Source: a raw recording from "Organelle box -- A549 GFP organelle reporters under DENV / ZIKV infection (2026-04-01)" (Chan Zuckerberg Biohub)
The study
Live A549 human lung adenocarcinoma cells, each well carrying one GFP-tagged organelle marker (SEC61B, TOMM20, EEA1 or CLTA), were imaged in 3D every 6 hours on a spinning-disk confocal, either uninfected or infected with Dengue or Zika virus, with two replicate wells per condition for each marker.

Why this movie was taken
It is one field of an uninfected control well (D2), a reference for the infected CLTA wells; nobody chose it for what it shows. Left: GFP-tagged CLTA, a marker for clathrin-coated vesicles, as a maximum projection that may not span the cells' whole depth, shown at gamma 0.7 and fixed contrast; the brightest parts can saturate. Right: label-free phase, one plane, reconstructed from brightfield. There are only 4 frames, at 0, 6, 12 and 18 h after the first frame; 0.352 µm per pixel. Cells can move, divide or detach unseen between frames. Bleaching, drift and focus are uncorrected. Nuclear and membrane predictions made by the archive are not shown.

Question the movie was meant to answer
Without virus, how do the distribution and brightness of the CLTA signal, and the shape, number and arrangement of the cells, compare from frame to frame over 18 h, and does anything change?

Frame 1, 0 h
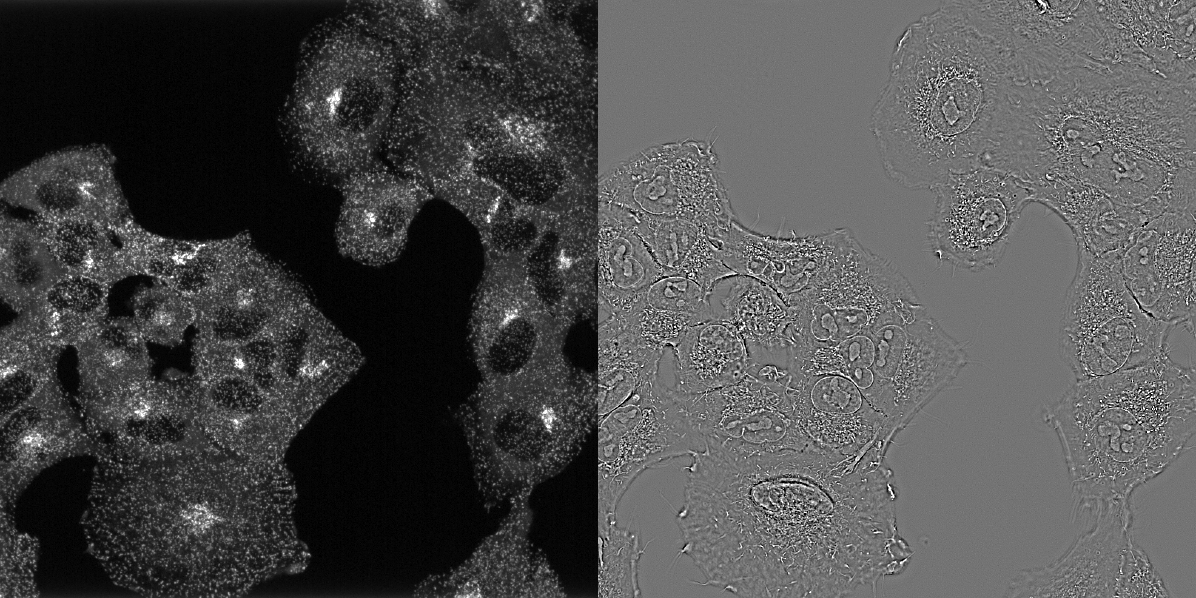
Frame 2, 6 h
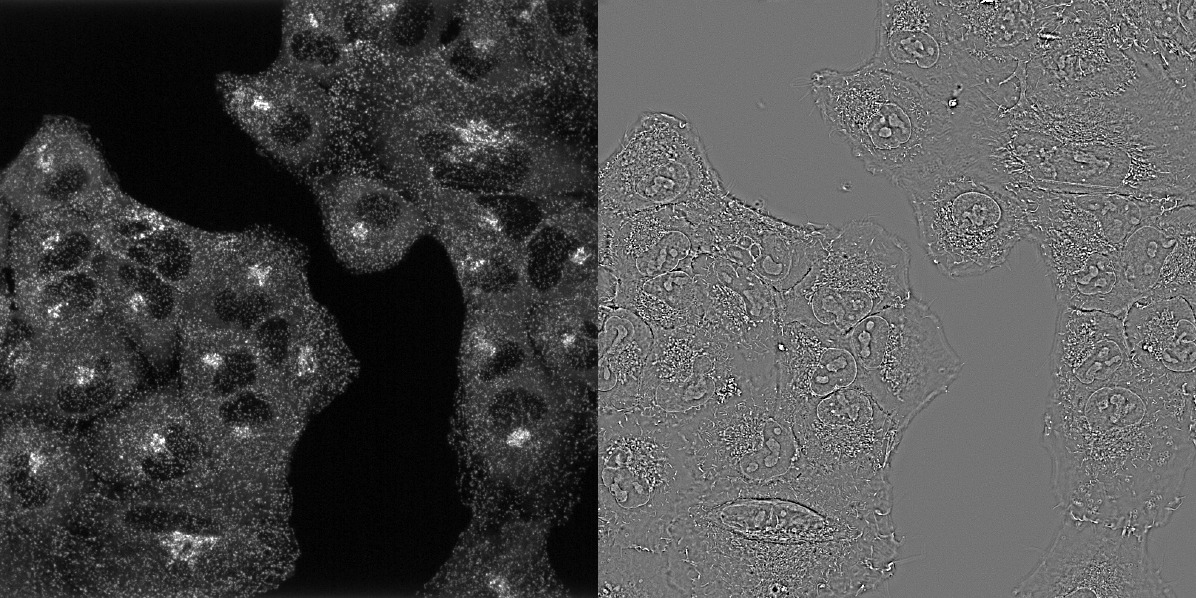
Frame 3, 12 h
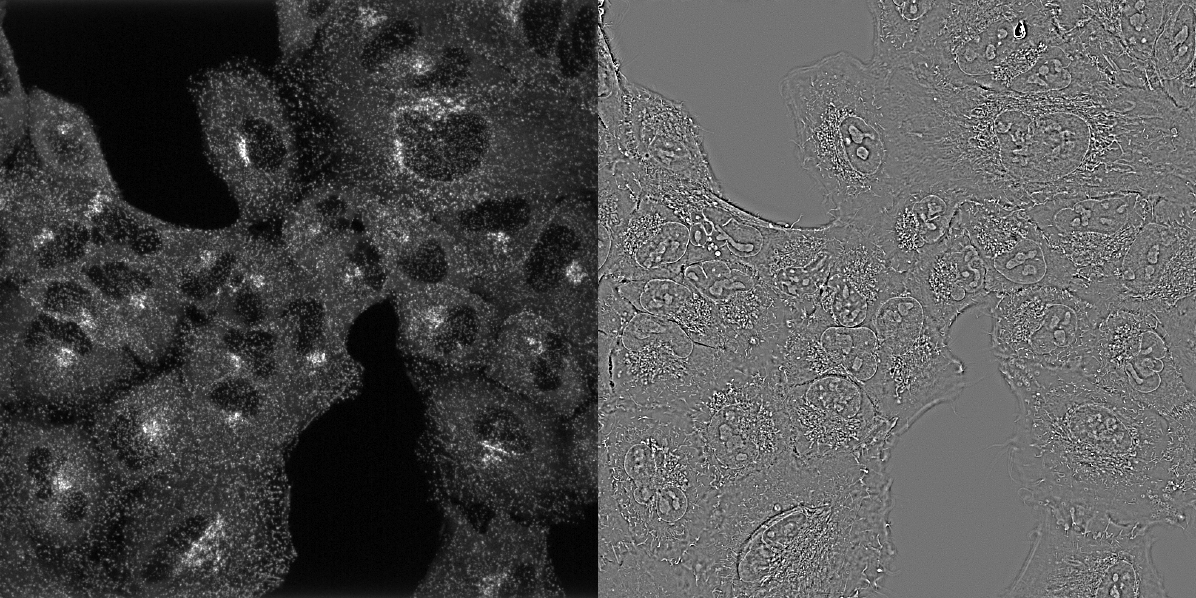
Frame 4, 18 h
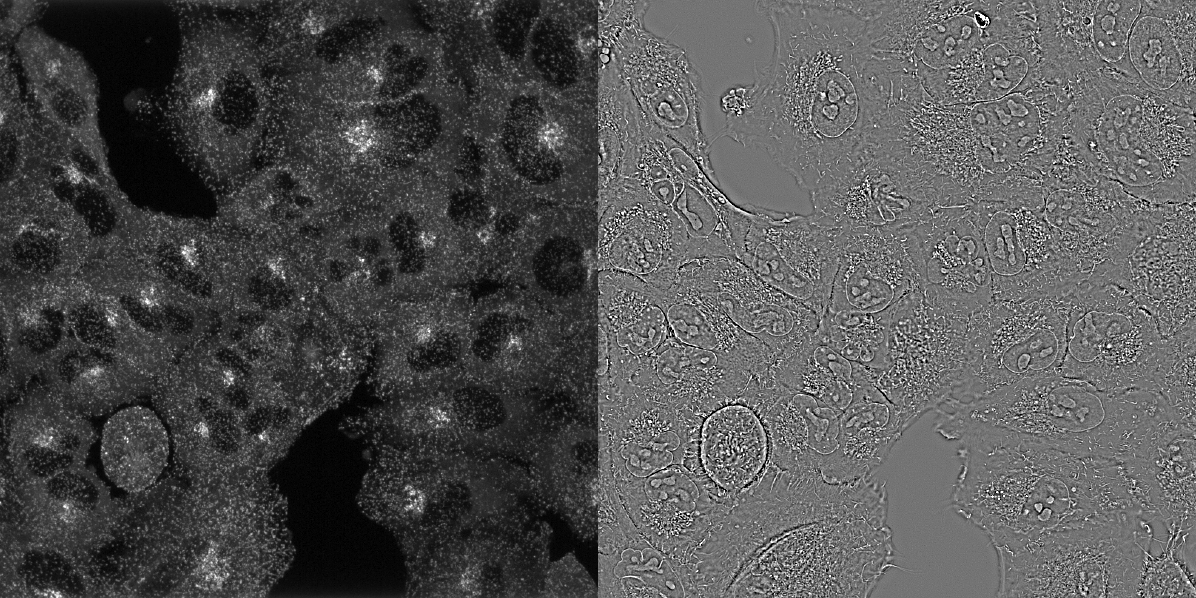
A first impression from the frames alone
Rounded, probably mitotic cell keeps many CLTA puncta but has no juxtanuclear cluster. Seen: a smooth oval cell, absent at 12 h, is filled with CLTA puncta and haze. It has no nuclear void and no perinuclear cluster, and a dark rim separates it from its neighbours. Known: the Golgi disperses in mitosis and clathrin can sit on spindles; reports disagree on whether coated pits stay active in mitosis. Inference: Golgi-associated coats were lost or dispersed while peripheral coats survived. Rounding stacks more membrane into the projection, so the punctum density cannot be compared directly with flat cells.

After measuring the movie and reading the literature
Dividing cell loses its bright clathrin cluster
One rounded cell at 18 h is very probably dividing: it has no large clathrin cluster but keeps many clathrin dots, and a smooth fan of clathrin beside what look like chromosomes suggests clathrin on the division spindle, which is already known.

At 18 h one smooth oval cell, about 25 by 30 µm, stands apart from its flat neighbours. At 6 and 12 h a flat cell with a nucleus and a bright juxtanuclear CLTA cluster occupies the same place, probably the same cell. There is no DNA or tubulin label, z-stack or later frame, so division is inferred.

The first reader's description holds, for one cell in one frame. With gamma undone, the area brighter than twice the cell's median is 49 and 58 µm² at 6 and 12 h and under 4 µm² at 18 h, while the median hardly changes. Clipping of the earlier clusters would understate this, and neighbours keep theirs. The missing nuclear void and higher punctum density are weaker: projecting a rounded cell could produce both, and puncta are indeed densest at the rim.

The reader missed a feature. Phase shows central rods and no nuclear outline, and beside the rods lies a smooth fan of CLTA haze, 1.53 times the rest of the cell. Its fine-scale variation is lower than in 100 of 100 bright-cluster windows in this movie, so it is not an ordinary cluster; finely dispersed Golgi is not excluded. A cell in another uninfected well is the control: two haze halves flank a darker plate that coincides with rods in phase. Against the spindle reading, the second half is not visible in our cell, its plate centre is not dark (1.17x), and 4 of 202 same-cell discs match the fan on one smoothness measure. Prometaphase or metaphase with clathrin on the spindle remains the best fit; apoptosis and a hidden interphase nucleus fit poorly.

The reader's inference that Golgi-associated coats were lost is too wide. A small patch remains here, and among five mitotic-looking cells in other movies three keep bright clumps or patches. Redistribution to differing degrees fits better. Which membrane carries the cluster, whether puncta lie on the surface, and whether uptake continues were not tested.

The record contains no analysis of this. The biology is known: endogenously GFP-tagged CLTA in mitotic HeLa cells lies on the spindle, in the cytoplasm and at coated pits; CLTA-GFP lies with tubulin on U2OS spindles; a review states that coated pits persist in mitosis though endocytosis is suppressed. This is an ordinary example. Its use is a caution: mitotic cells should be set aside before cluster loss in infected wells is read as a virus effect.

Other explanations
1) Apoptotic or detaching cell, about 3%: for, rounding and moat; against, smooth outline, no blebs, no condensed round bodies, rods like those in the control cell. Later fragmentation untestable, the movie ends. 2) Rounded interphase cell with hidden nucleus and cluster, about 5%: for, a maximum projection can fill a void and may miss a cluster outside its depth; against, overlying puncta cannot hide a brighter patch in a maximum projection, and phase (one plane) shows no nuclear outline or nucleoli. 3) Fan is a dispersed Golgi/TGN patch, about 20%: for, one-sided, next to no clear second half; against, smoother than 100 of 100 cluster windows. Those windows are intact interphase clusters, so finely vesiculated Golgi is not excluded. 4) Display or projection artefact for the cluster loss, under 2%: 2 saturated pixels in the cell; clipping of the 6 and 12 h clusters would understate, not create, the loss; neighbours in the same frame keep clusters. Projection could by itself create the missing void and the raised puncta density.

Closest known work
Nearest, opened: PMC7875487, endogenous CLTA-FKBP-GFP in HeLa; its text puts mitotic clathrin on the spindle, in the cytoplasm and at coated pits. Same tagged protein and same three pools; differs in cell line, and the passages read do not describe the juxtanuclear cluster. Left as new: only the A549 example and the uneven survival of bright clumps, in too few cells to claim. PMC2994903 (opened): CLTA-GFP with alpha-tubulin on U2OS spindles; transfected, fixed, with a spindle marker. PMC13400153 (opened): review; clathrin on kinetochore microtubules, coated pits still present in mitosis while endocytosis is suppressed. PMC3924242 (opened): mitotic shutdown of clathrin-mediated endocytosis; uptake is not measured here. PMC2518958 (opened; title says spindle-associated, passages read concern cell-cycle recovery). PMC3702553 (opened, a check, no match; abstract). PMC3849811 (persistence of endocytosis in mitosis): not available, title seen as a citation in a check. PMC8215223 (abstract): mitotic Golgi fragmentation. PMC6163544 (abstract): RAB5 vesicles cluster at spindle poles.

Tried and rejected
Puncta density as proof of surviving coats: rejected, rounding stacks membrane and rim enrichment is expected from projection. Second spindle half near (140, 439): not raised, 1.01x. Bright upper patch as spindle: rejected, coarse (fine variation 0.581). ZIKV1_3 streak as spindle: unresolved, 0.432 lies inside the cluster range. Other crops in uninfected1_8 frame 4 and ZIKV1_3 frames 3 and 4 were not counted as mitotic. Area above twice the median in the rosette and DENV1_7 cells includes the spindle-like body and is not used as cluster size. No virus comparison: too few mitotic cells.

